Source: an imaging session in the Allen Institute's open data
# Two ways of responding among somatostatin cells in the visual cortex of a mouse drifting in and out of alertness

Thirty-seven minutes into an hour of watching pictures it knew well, this mouse stopped running and sat for seven minutes while its pupil shrank. Most of the somatostatin neurons under the microscope all but stopped answering the screen. A few cells near the surface carried on, each responding whenever one particular picture came round. When a film began at the end of the session, the roles reversed: the majority became more active than the pictures had made them, and most picture specialists fell nearly silent.

One genetic label thus covered two very different ways of responding. Many of the same cells also responded to the mouse's own eye movements, even in front of a blank screen, and four neighbours burst together mainly when it was alert but not running.

## The circuit and the experiment

Somatostatin (Sst) cells are inhibitory neurons that mainly contact the dendrites of pyramidal cells. Other work shows that in the upper layers they receive little direct input from the thalamus. They pool the output of nearby pyramidal cells through synapses that strengthen with repeated firing, so they are recruited late and by sustained activity. Acetylcholine acts on them, and interneurons expressing vasoactive intestinal peptide (VIP) inhibit them (reviewed by Yavorska and Wehr, 2016). They are usually thought of as a brake that tightens as the local network gets busier.

Here, Sst cells carrying the calcium indicator GCaMP6f were imaged about 11 times a second in a 135-day-old male mouse, head-fixed but free to run. One plane lay in primary visual cortex (V1), 183 µm deep. Two lay in the neighbouring lateromedial area (LM), at nominal depths of 75 and 175 µm. They held 30 neuronal signals, 5 in V1 and 25 in LM. One of these came from a looped process, probably a dendrite, and is counted with the cells. Three further structures did not look like neurons.

The mouse had been trained to report changes among eight natural pictures and had seen them in 23 earlier sessions. On this day it only watched, without rewards. A picture flashed for 250 ms every 750 ms and repeated until another replaced it. The hour contained 347 changes and 194 omitted flashes. Five minutes of grey screen came before and after, followed by ten repeats of a 30-second film.

The mouse ran during 26% of the flashes. During another 28% it sat still with its pupil at about two-thirds of the running diameter. I call that state drowsy, although sleep was not measured. Group values below are medians across cells unless stated otherwise.

## Two ways of seeing the same pictures

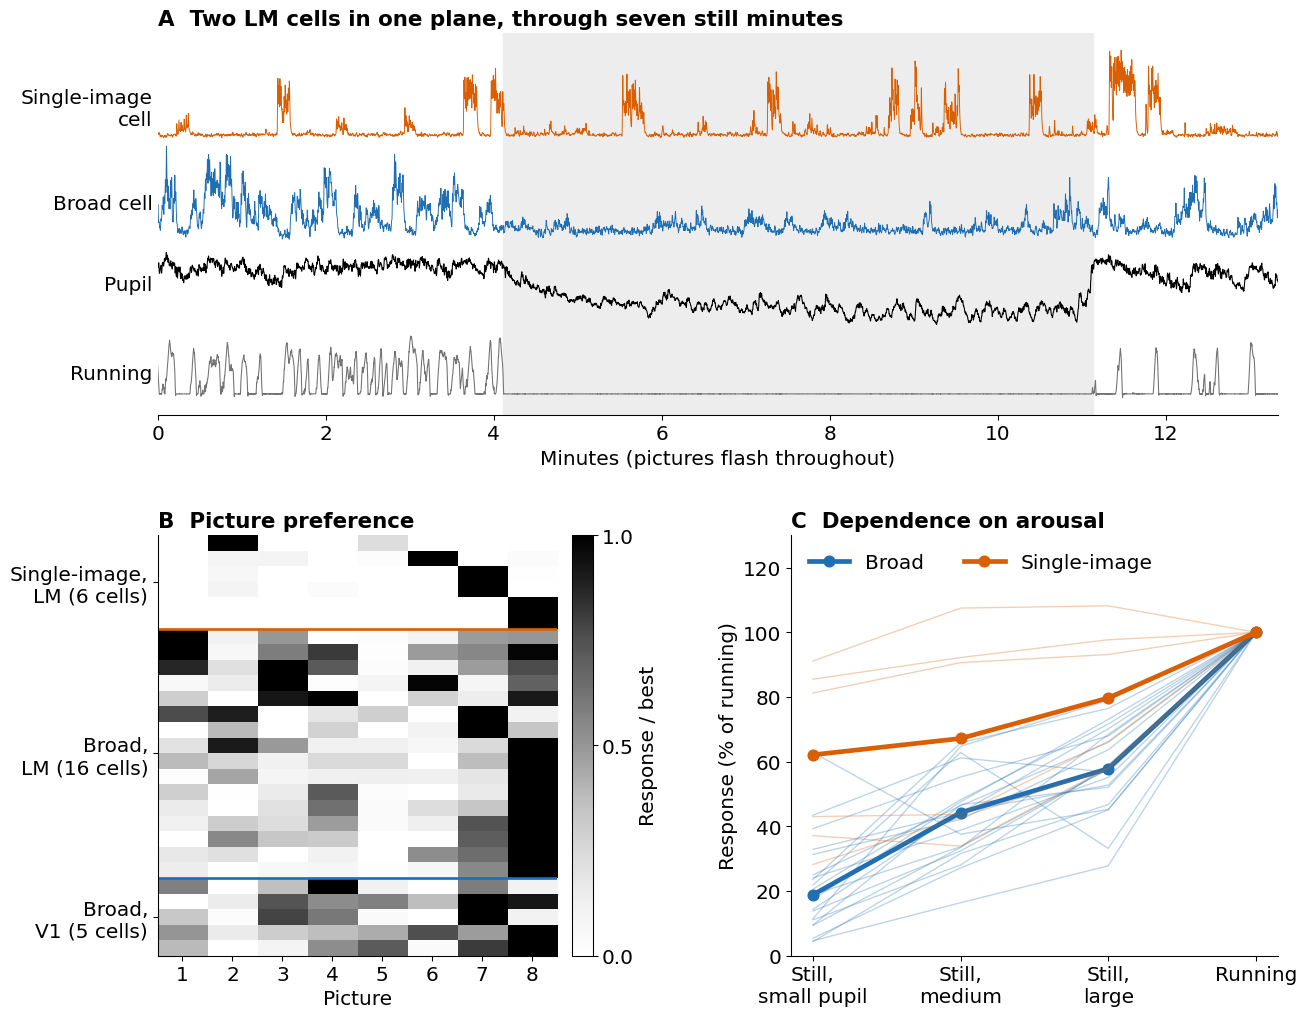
### 1. Six superficial LM cells each answer one picture

Of the 30 cells, 27 responded reliably to at least one picture. Twenty-one were broadly tuned (panel B). A typical broad cell answered four of the eight pictures, and its second-best picture gave 74% of its best response. Nine of the 16 broad cells in LM shared the same favourite, as expected if they draw on a common pool of pyramidal cells.

The other six were single-image cells. Their second-best picture gave just 7% of the best response. No cell fell between the least selective of these (23%) and the most selective broad cell (38%). Their responses were also large, a 66% rise in fluorescence against 15% in broad cells. Between them they preferred four different pictures, and each kept its preference across independent halves of the trials.

All six lay in the shallowest LM plane, where they made up 6 of 11 responsive cells. None of the 16 responsive cells in the two deeper planes was like them.

A cell that averages many differently tuned neighbours should not be this selective. My guess is that these cells are dominated by a few strong, similarly tuned inputs, or have a high threshold. They may be a distinct Sst subtype. They may also not be Sst cells: this mouse line labels some fast-spiking interneurons, about 3% of labelled cells in upper V1 and 6–10% elsewhere (Hu and colleagues, 2013). Such rates would not readily account for half the responsive cells in a plane, but nothing here establishes their identity.

### 2. From running to drowsiness, the broad cells' response falls fivefold

Every broad cell responded less when the mouse was drowsy (panels A and C). Relative to running, and allowing for slow drift, the response was 58% in a still mouse with a large pupil, 44% with a medium pupil and 19% with a small one. About half of the full swing therefore happened without any locomotion, and 19 of the 21 cells tracked pupil size during stillness alone. The five V1 cells were hit hardest, keeping only 9%.

Single-image cells kept 62% of their running response. They were not uniform: three kept 81–91%, and three kept 28–43%, within the broad cells' range. The five broad cells in the same plane kept 25%, but they are too few to rule out an effect of depth. Gaze did not explain the contrast, since the groups kept 19% and 61% when the eye was near its resting position.

This changed what the cells conveyed. From a single flash, the broad cells together identified the picture 79% of the time during running and 39% during drowsiness, where chance is 12.5%. The six single-image cells scored 59% in both states, about what recognising four pictures and guessing the rest would give. Information about the pictures evidently still reached LM in the drowsy mouse, while most Sst cells there responded only weakly.

A popular model holds that running activates VIP cells and so silences Sst cells. These cells did the opposite, in agreement with V1 recordings in which running increased Sst responses to large stimuli (Dipoppa and colleagues, 2018). Probably arousal raises pyramidal firing, strengthening synapses magnify that rise, and acetylcholine adds to it. Calcium imaging can miss sparse spikes, so the change in firing may be less than fivefold.

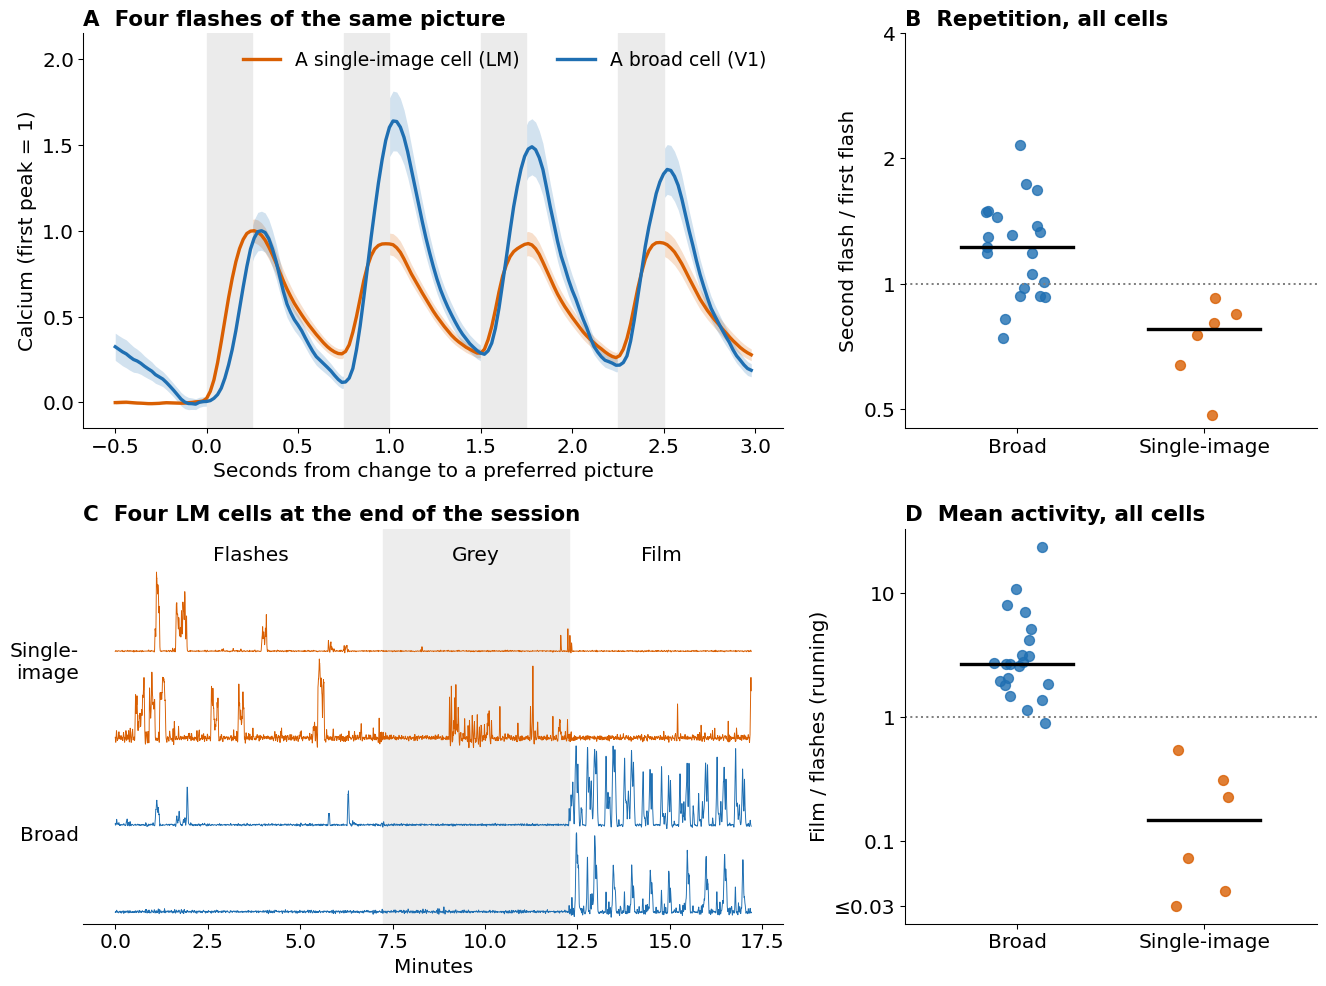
### 3. Repetition weakens one group and spares the other

When a preferred picture first appeared and then repeated, all six single-image cells responded less the second time, three of them significantly. Allowing for calcium left over from the first flash, the second response was 0.78 of the first. In broad cells it was 1.23 (panel B). Seven broad cells grew significantly and none shrank significantly. Two V1 cells grew by about 70%, and panel A shows one of them. The pupil did not widen, nor the mouse speed up, between the two flashes.

An omitted flash lengthens the grey gap from 0.5 to 1.25 seconds. With the same allowance, the broad cells' next response was on average 25% smaller, as if the pause let them run down. Single-image cells showed no consistent change.

The growth in broad cells is the less secure half of this result. Without the allowance for leftover calcium the second-flash ratios were 0.59 and 1.11, and on that measure the growth appeared during running but not during stillness. It also tended to vanish when the preceding picture had already driven the cell. That suggests a memory of recent activity and not of a particular picture. Strengthening synapses shared between pictures would behave this way, but so could the indicator's own nonlinearity. Both depressing and sensitizing Sst cells are known in V1, although there the depressing kind was commoner (Heintz and colleagues, 2022).

Over the hour, the cells gave no trustworthy sign of adaptation. Resting brightness changed more than twofold in 23 of the 27 responsive cells, some up and some down, as happens when the focal plane creeps. Response size followed brightness closely (rank correlation 0.91).

### 4. A film drives the broad cells and leaves the specialists mostly quiet

The film was a much stronger stimulus for broad cells than the pictures on which the mouse had been trained (panel D; panel C shows extreme examples). With the mouse running in both cases, their mean activity was 2.7 times that during the last 16 minutes of flashes, and it was higher in 20 of 21 cells. Each cell's best moment in the film gave 2.5 times the peak evoked by its best picture during running. The time course repeated almost exactly, with a correlation of 0.97 between odd and even showings.

All six single-image cells went the other way, falling to 0.15 of their activity during flashes. Four had essentially no repeatable film response, including two that had grown brighter over the session and so had not slipped out of focus. The remaining two answered brief moments of the film, reaching about 50% and 70% of their best picture response. The five broad cells in the same plane all preferred the film.

The pupil was larger during the film, and the mouse tended to run at the same points in each showing. Yet at similar pupil sizes the broad cells' advantage was still 2.4-fold, and it remained in 19 of 21 cells.

Continuous motion should supply the sustained pyramidal firing that recruits Sst cells best, whereas brief flashes keep interrupting it. The film was presumably also less familiar, and this session cannot separate the two explanations. The specialists probably just found their feature rare in the film. Another cell in their plane was their mirror image: it barely answered any picture but responded strongly to one moment of the film.

### 5. These LM cells respond before the V1 cells

LM is usually placed downstream of V1, yet its Sst cells were recruited first. In the alert mouse they reached half their peak 90 ms after picture onset, against 130 ms for the V1 cells (range 110–165 ms). At matched depth, the LM figure was 80 ms. The fastest LM cells were halfway up by 50–60 ms.

The order depended on the picture. One picture recruited both areas at about 100 ms, while two others gave LM a lead of roughly 60–70 ms. The delay therefore looks less like a fixed property of an area than like the time local excitation takes to build to an Sst cell's threshold, which depends on what that patch of cortex is seeing. With only five V1 cells, and a difference shorter than one imaging frame, this is a tentative result. It does not imply that visual signals reach LM first.

## What the cells do when the mouse acts

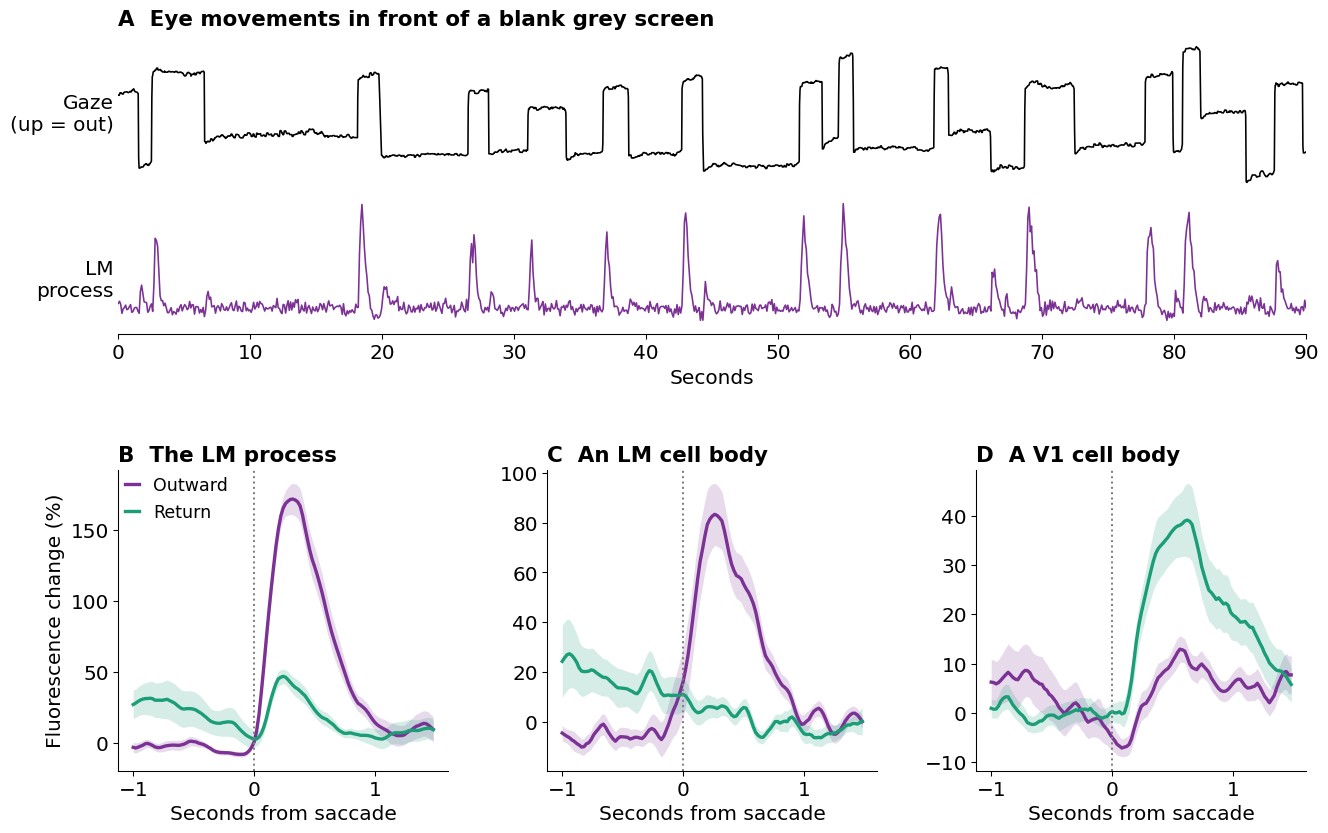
### 6. Sst cells signal the direction of eye movements

Before the film, the mouse made 370 rapid horizontal eye movements, or saccades. Typically the eye jumped away from its resting position and later jumped back. I call these outward and return saccades. Twenty-one of the 30 cells were excited by saccades, typically by only about 9% in fluorescence. Fourteen, all in LM, clearly preferred the outward direction, and two preferred the return.

The looped process in LM was almost a pure saccade detector. No picture excited it, but it responded to 94% of outward saccades. Its fluorescence rose on average by 99% after outward and 11% after return movements, reaching half its peak in about 120 ms. Of its 152 large calcium events, 93% came within 0.7 seconds after a saccade, where chance would give 6%.

The responses did not need a picture sweeping across the retina. Eleven cells responded significantly on the blank grey screen, although only 64 saccades occurred there. All four panels show this condition, in which the process peaked at 170% (panels A and B); panels C and D show two of the strongest cell bodies. Nor was this brain movement: similar shifts of the tissue without a saccade changed the process's signal by 1%, while saccades with almost no shift changed it by 90%.

Saccades often announced locomotion, and an outward one preceded 60% of running starts. Still, 17 cells responded to outward saccades with no running in the next second. Return saccades mostly coincided with running, so the two cells preferring them are harder to interpret.

In mouse V1, direction-selective saccade responses survive silencing of the retina and depend on input from the pulvinar, a higher-order part of the thalamus (Miura and Scanziani, 2022). A similar signal may reach Sst cells in LM, delivering a pulse of dendritic inhibition just after the gaze shifts. But vision may contribute. Three of the outward-preferring cells, all single-image cells, stayed active while the gaze was held out, even on grey, as they might if the screen's edge had entered their view.

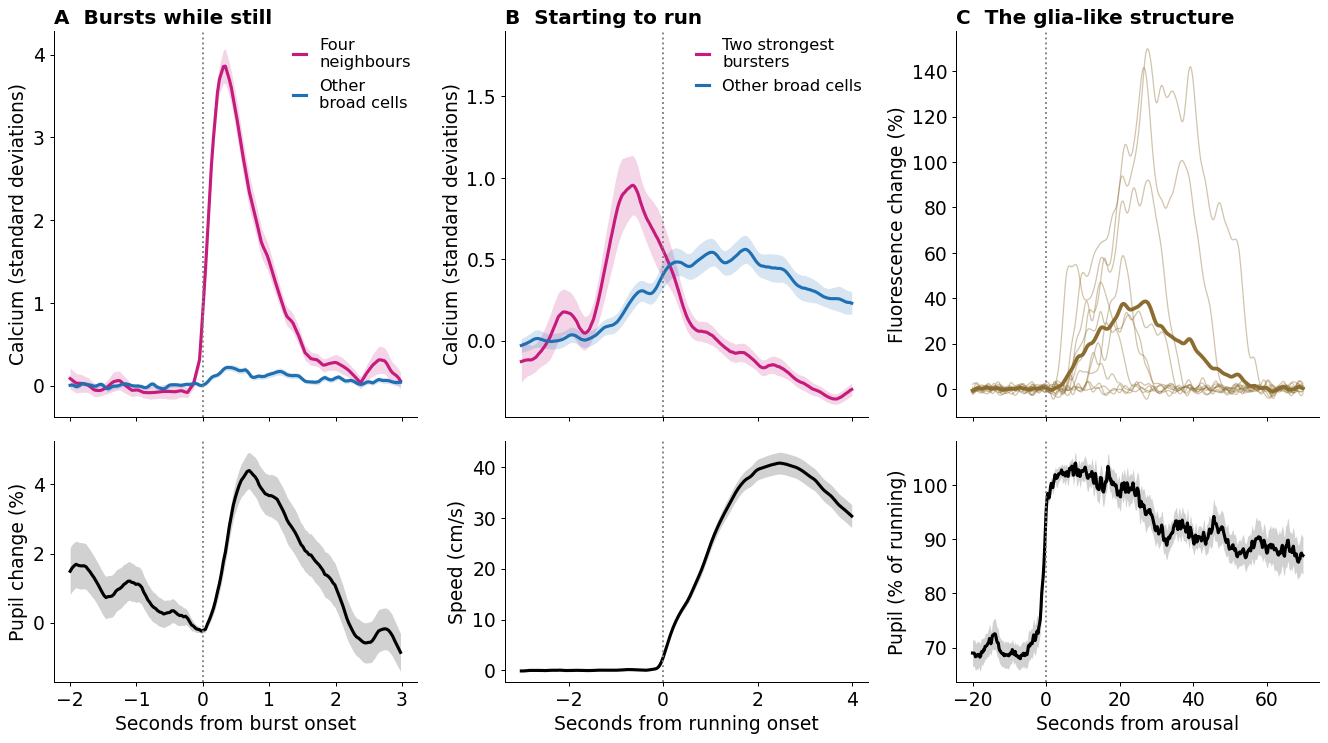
### 7. Four neighbours burst together in alert stillness

Four broad cells in one corner of the deeper LM plane shared large bursts lasting under a second (panel A). They lay closer together than almost any other set of four cells in that plane. A fifth, further off, joined over half the bursts, and other broad cells barely took part. Each of the four gave at least three times the signal of the surrounding tissue, so they were not merely sharing background glow.

The 103 bursts kept to a narrow behavioural state. They came 3.1 times a minute when the mouse was still but alert, 0.3 times a minute when it was drowsy, and never in 18 minutes of running. Twenty-nine occurred on the grey screen. Of 64 bursts with no running nearby, 53 were followed by a widening of the pupil, which averaged 4% across all 64. Calcium peaked after 0.3 seconds and the pupil after 0.7.

The two strongest bursters also led the population into locomotion (panel B). Across 68 running starts, their activity peaked 0.6 seconds before the wheel moved and then dropped below baseline. Other broad cells peaked one to two seconds after the start. Yet bursts were poor predictors of running: a run followed 19% of bursts from rest, and 17% of comparable moments without regard to bursts.

Omitted flashes left most cells quiet, as is usual for Sst cells in this task, where VIP cells respond to omissions (Najafi and colleagues, 2025). The strongest burster was an exception. In alert stillness it gave a large event during 24% of omissions, against 9% of ordinary gaps. Since it also burst on a steady grey screen, a longer gap may simply give it more opportunity. It need not be signalling a broken expectation.

The bursts probably mark brief alerting events. Their concentration in one patch suggests a local input, perhaps amplified by electrical coupling among Sst cells. Another possibility is that this patch sees the mouse's own whiskers move. Whisking was not measured.

### 8. A glia-like structure responds slowly when the mouse rouses

Beside the bursting cells lay an irregular body inside a diffuse, bushy halo. It hardly responded to pictures, and its calcium moved on a different timescale (panel C). After 7 of 11 abrupt transitions from a small to a large pupil, it produced a swell that peaked about 25 seconds later. A random stretch of recording contained such a swell 17% of the time. Its swells typically lasted 18 seconds at half height, and a smaller neighbouring structure peaked sooner, at about 12 seconds.

Only 1 of 20 running starts away from these transitions was followed by a swell, although many came in the first 25 minutes, when the structure was dimmer and gave no swells at all. Three of the ten swells arose in an already alert mouse.

Shape and speed suggest an astrocyte that had come to express the indicator. Astrocytes in visual cortex respond to noradrenaline, and follow changes in pupil size more closely than running speed (Reitman and colleagues, 2023). That identity is a guess, and an unhealthy neuron is an alternative.

## What this session suggests

In this mouse, Sst activity was far from a single brake. The broad majority behaved as pooling cells should: they depended steeply on arousal, held up under repetition and preferred the film. A superficial minority was sharply selective and weakened with repetition, and half of them were barely affected by drowsiness. The groups were defined by picture preference alone, so the differences in arousal and repetition support the division; quietness in the film may follow from selectivity itself. If calcium reflects their output, the dendritic inhibition supplied by these cells in a drowsy mouse is both weaker and more dependent on which picture is on the screen.

All this rests on 30 signals in one animal, with no recording of the cells' inputs or targets. The single-image cells come from one plane whose stated depth is unusually shallow for Sst cell bodies. Whether they are a subtype, a product of training or a quirk of labelling remains open.

